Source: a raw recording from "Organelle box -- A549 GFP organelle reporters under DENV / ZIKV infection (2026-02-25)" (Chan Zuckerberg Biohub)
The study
Live A549 human lung adenocarcinoma cells, each well carrying one GFP-tagged organelle marker, are imaged every 6 h on a spinning-disk confocal with Dengue virus, with Zika virus, or uninfected (two wells).

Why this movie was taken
It is one of 9 fields from Dengue well C5 with the GOLGA2 marker, in a collection comparing organelles across conditions; it was not chosen for what it shows. Left panel: GFP-tagged GOLGA2, a marker for the Golgi apparatus, as the archive's maximum projection, which may not span the cells' whole depth. Right panel: label-free phase of the same field, one plane. Four frames, at 0, 6, 12 and 18 h after the first; filming began a few hours after virus was added (exact delay and dose not given). 0.352 µm per pixel. Only a minority of cells on this plate appear to carry the tag. No channel reports which cells are infected. Fluorescence is reduced in size and shown with gamma 0.7 and fixed contrast; the brightest parts can saturate. Bleaching, drift and focus are not corrected. Cells can move, divide or detach unseen between frames.

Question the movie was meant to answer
Do the GOLGA2 signal and the cells' appearance in phase change over 18 h in a Dengue-exposed well, and if so, how?

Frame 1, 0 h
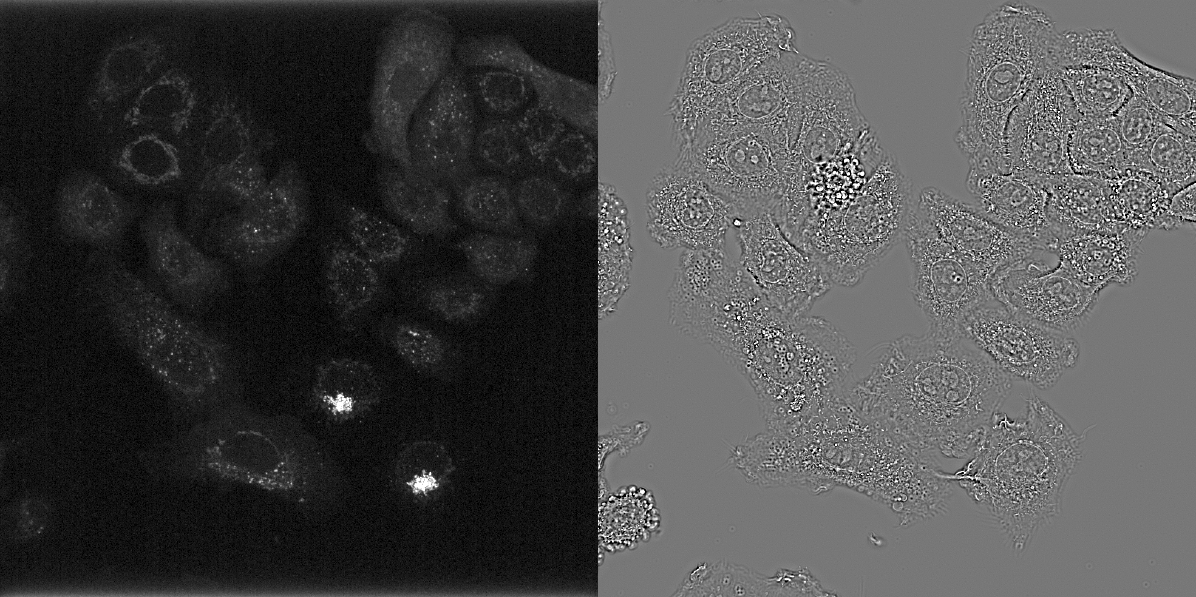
Each A549 cell normally gathers its Golgi stacks beside the nucleus, where dynein draws them along microtubules toward the centrosome. GOLGA2 (GM130) sits on the cis face, helping tether vesicles arriving from the ER and link stacks into a ribbon. In other work, Dengue replicates on remodelled ER membranes, buds into the ER lumen and leaves through the Golgi, where furin cleaves prM in the trans-Golgi network (PMC10653854). In Vero and BHK-21 cells, Dengue left GM130 diffuse through the cytoplasm by 48 h (PMC8648732). The experiment therefore asks whether this export route changes its shape or tag level as infection proceeds.

At this point two cells hold a compact Golgi, a dense cluster on one side of the nucleus, so bright that its core is partly saturated. A larger neighbour carries a much dimmer, looser band of granules along one side of its nucleus, plus a faint nuclear rim. The band is nearer in brightness to the untagged-looking cells than to the two bright ones, so it may be weak tag or autofluorescent granules. Most other cells show only haze, scattered puncta or perinuclear rings, which may also be autofluorescence or weak tag rather than Golgi. In phase most cells, including the two bright ones, are flat and attached, with clear nuclei and nucleoli; a granular, rounded body on the left-hand island and another near the edge are probably dying cells. Virus has been present for hours, so this is no uninfected baseline, and neither the loose band nor the rounding can be assigned to Dengue.

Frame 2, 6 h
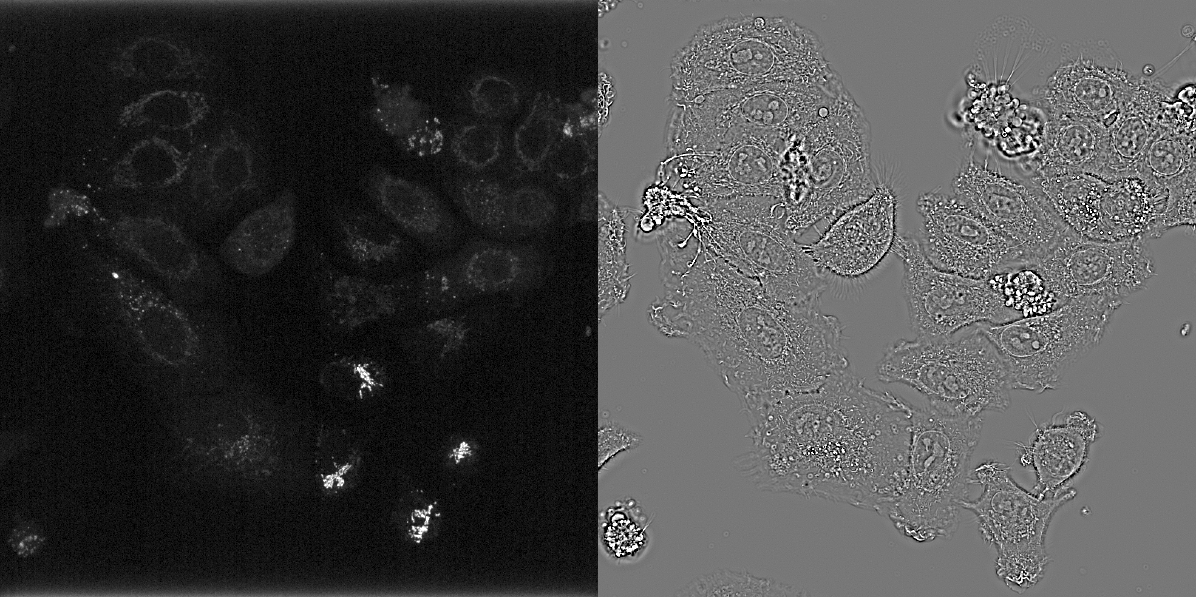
The two brightly tagged cells have probably each divided: where there were two bright Golgi there are now four, in two neighbouring pairs, each in its own attached cell in phase. Each holds roughly 40 to 70% of a parent's GOLGA2 signal, as partition between daughters would give. Mitosis itself fell between frames, so arrival of other bright cells is not strictly excluded. In other work, CDK1 phosphorylates GM130 at mitotic entry, which favours importin-α binding, blocks the vesicle tether p115 and helps the ribbon break up (PMC6754406); daughters then rebuild it. These four Golgi remain bright and juxtanuclear, but now form branching strands and clumps rather than dense rosettes, which fits post-mitotic reassembly at least as well as a Dengue effect. The larger cell's loose band has become a scatter about 40% dimmer; untagged-looking neighbours dimmed too, so part of this is probably imaging.

The largest change is death elsewhere: granular, blebbing bodies rise from two to six or seven. One mass, perhaps two cells, tops the right-hand island, others sit within it and at its outer edge, and a left-edge cell has shrunk, leaving retraction fibres. Their patchy fluorescence is probably autofluorescence, not Golgi. Two other fields of this Dengue well show the same burst over these hours, while three fields from the two uninfected wells show no such rise. Exposure to virus or its inoculum may therefore contribute, but most neighbours stay flat and no signal identifies infected cells.

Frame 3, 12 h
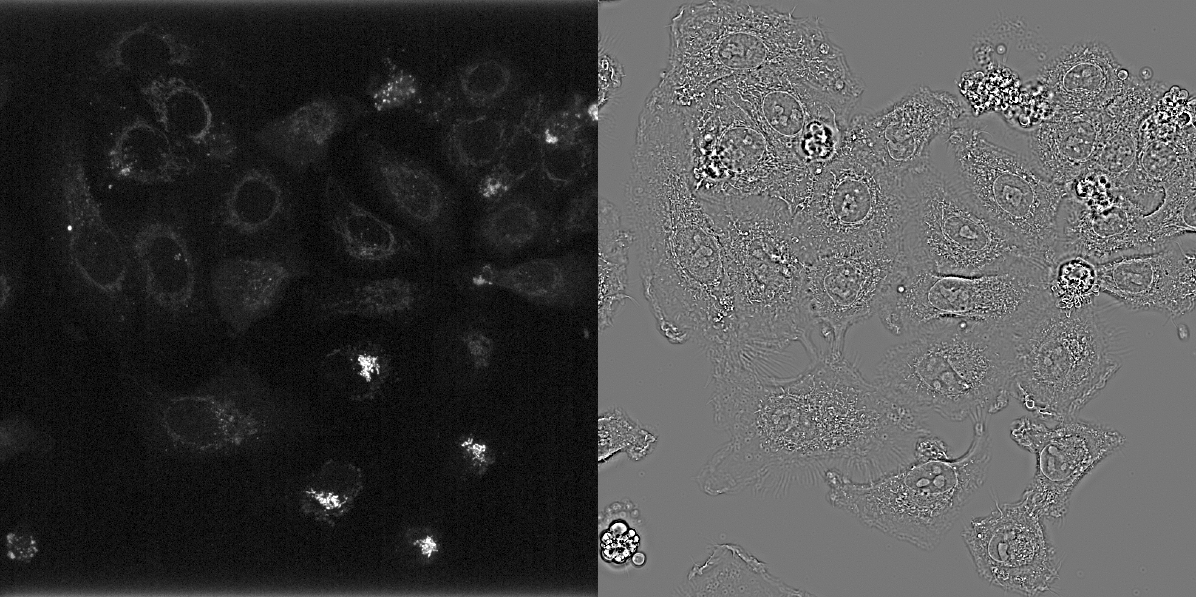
The four tagged cells keep bright, one-sided Golgi beside their nuclei six hours on, and their summed GOLGA2 signal is unchanged from 6 h, so the cis-Golgi has neither dispersed nor obviously lost its tag, though saturation would hide modest changes. Two Golgi have drawn together: the uppermost's branching strands are now a dense cluster, and the lowest, open and fragmented at 6 h, is compact, its spread down by nearly half. The third forms a cap along its nucleus, while the fourth keeps about the same extent. The lower-right pair has also flattened and spread, which fits daughters finishing recovery from mitosis, with dynein probably regathering the stacks. Infection of these cells is not excluded.

The large cell's granules now sit at one end of a clearly outlined nucleus, but they are no brighter than at 6 h, although two untagged-looking neighbours have recovered. Its loss since the start is therefore probably more than a passing focus change; bleaching of a weak tag or a real decline both remain possible.

Elsewhere, living cells have migrated and spread, joining the two islands. Granular, rounded bodies persist among them. One new body on the right lies where granular but attached cells lay at 6 h, so death continues more slowly, and two bodies now lie against or close to the nuclei of upper-left cells. Their patchy glow resembles autofluorescence and their cause stays unknown.

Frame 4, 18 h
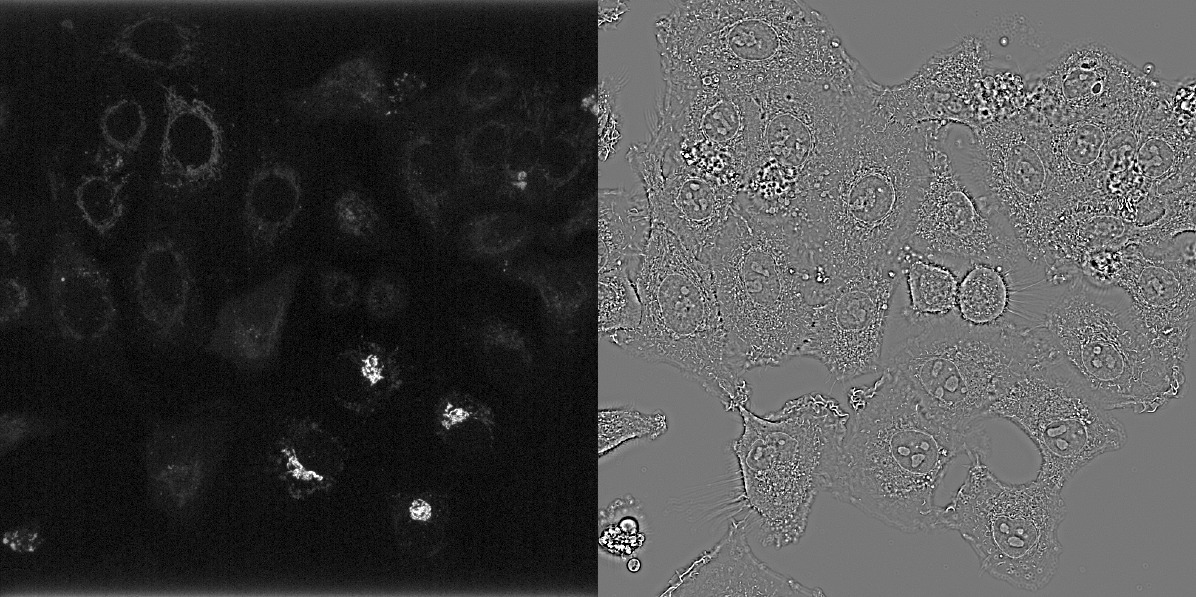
The four brightly tagged cells keep intact, juxtanuclear Golgi to the end, so this Dengue-exposed field shows no GOLGA2 loss or scattering in them. Their summed signal has risen by roughly a sixth since 12 h, as growing daughters enlarging their Golgi would show. Their stacks are still being rearranged: one cap has lengthened into a curved ribbon along its nucleus, the lowest Golgi has rounded into a tight knot of loops, and the other two stay clustered. Bright Golgi in the uninfected wells take similar clusters and nuclear caps. Stack linking and dynein transport therefore probably still work, although four cells, likely from two parents, with unknown infection status, cannot exclude an effect of Dengue.

The large, dim cell has apparently contracted, leaving retraction fibres, and its perinuclear signal has fallen again, to little more than a third of its starting level. Bleaching, thickening or real loss could explain this decline.

Two small, rounded neighbours, each with a nucleus, have replaced one elongated cell, so it probably divided recently; proliferation continues in the well. Other living cells spread and close gaps. Granular bodies persist without a clear wave of new death, and some have lost glow, as degrading debris might.

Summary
A549 cells hold their Golgi beside the nucleus through dynein transport, while GOLGA2 helps tether vesicles and link stacks. In other work, Dengue particles leave through this organelle. At 0 h, already hours after virus addition, two cells carried bright, compact Golgi and a larger cell a dim, looser band of uncertain nature. By 6 h there were four bright Golgi in two neighbouring pairs, so both cells had probably divided and were rebuilding the branching stacks that their daughters inherited. By 12 h two had condensed and the lower-right pair had spread. At 18 h all four Golgi remained beside their nuclei, now as a curved ribbon, a looped knot and two clusters, with a slightly higher total signal. The large cell's signal fell by 6 h, did not recover, and ended at little more than a third of its start. Around them, cells died mainly between 0 and 6 h, when granular bodies rose from two to six or seven, while survivors migrated and joined the islands. Another cell probably divided before 18 h, so growth and death ran side by side.

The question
The movie answers this partly. GOLGA2 changed arrangement, from dense clusters (0 h) to strands and clumps (6 h), then mixed clusters, ribbon and knot (12 and 18 h), without lasting dispersal or obvious loss in the bright cells. Probable division explains the largest change without needing Dengue, and bright cells in the uninfected wells show similar clusters and caps. Others saw GM130 become diffuse 48 h after Dengue infection in Vero and BHK-21 cells (PMC8648732), perhaps later than this movie reaches.

Phase shows the clearer change. The area of granular, blebbing bodies at least doubled by 6 h in this and two other fields of the Dengue well, but did not rise in three fields from the two uninfected wells. That links death to the Dengue well, not yet to infection: it is one well, infection is unmarked, and an inoculum or handling effect would look the same. The timing is early, since A549 cells fully infected with Dengue showed little death at 28 h in other work (PMC3966871). More Dengue wells, mock inoculum and Dengue antigen staining would separate these. Only four bright cells and saturation limit the Golgi reading.

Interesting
First, two cells with diffuse whole-cell haze in the right-hand island at 0 h had apparently given way to blebbing bodies there by 6 h. Stress-related autofluorescence or released tag might precede death. Confidence is low, because identities were not followed and other hazy cells look alive at 18 h. Frequent imaging with a caspase reporter and untagged cells would test it.

Second, granular bodies lie against or close to nuclei of living upper-left cells at 12 and 18 h, and some have lost glow. Neighbours may be engulfing corpses, a known behaviour of airway epithelial cells (PMC7448217). Confidence is low to moderate, since one phase plane cannot separate inside from above. Z-stacks with membrane and lysosome dyes would.

Third, probable sister cells rebuilt differently shaped Golgi: by 18 h one of the upper pair held a long ribbon and its sister a cluster, and one of the lower-right pair a round knot. Unequal inheritance, centrosome position or cell spreading could cause this. The upper pair's difference is clear, the lower pair's modest, and the cause unknown. Tracking from mitosis with a centrosome marker, then staining for Dengue antigen, would help.

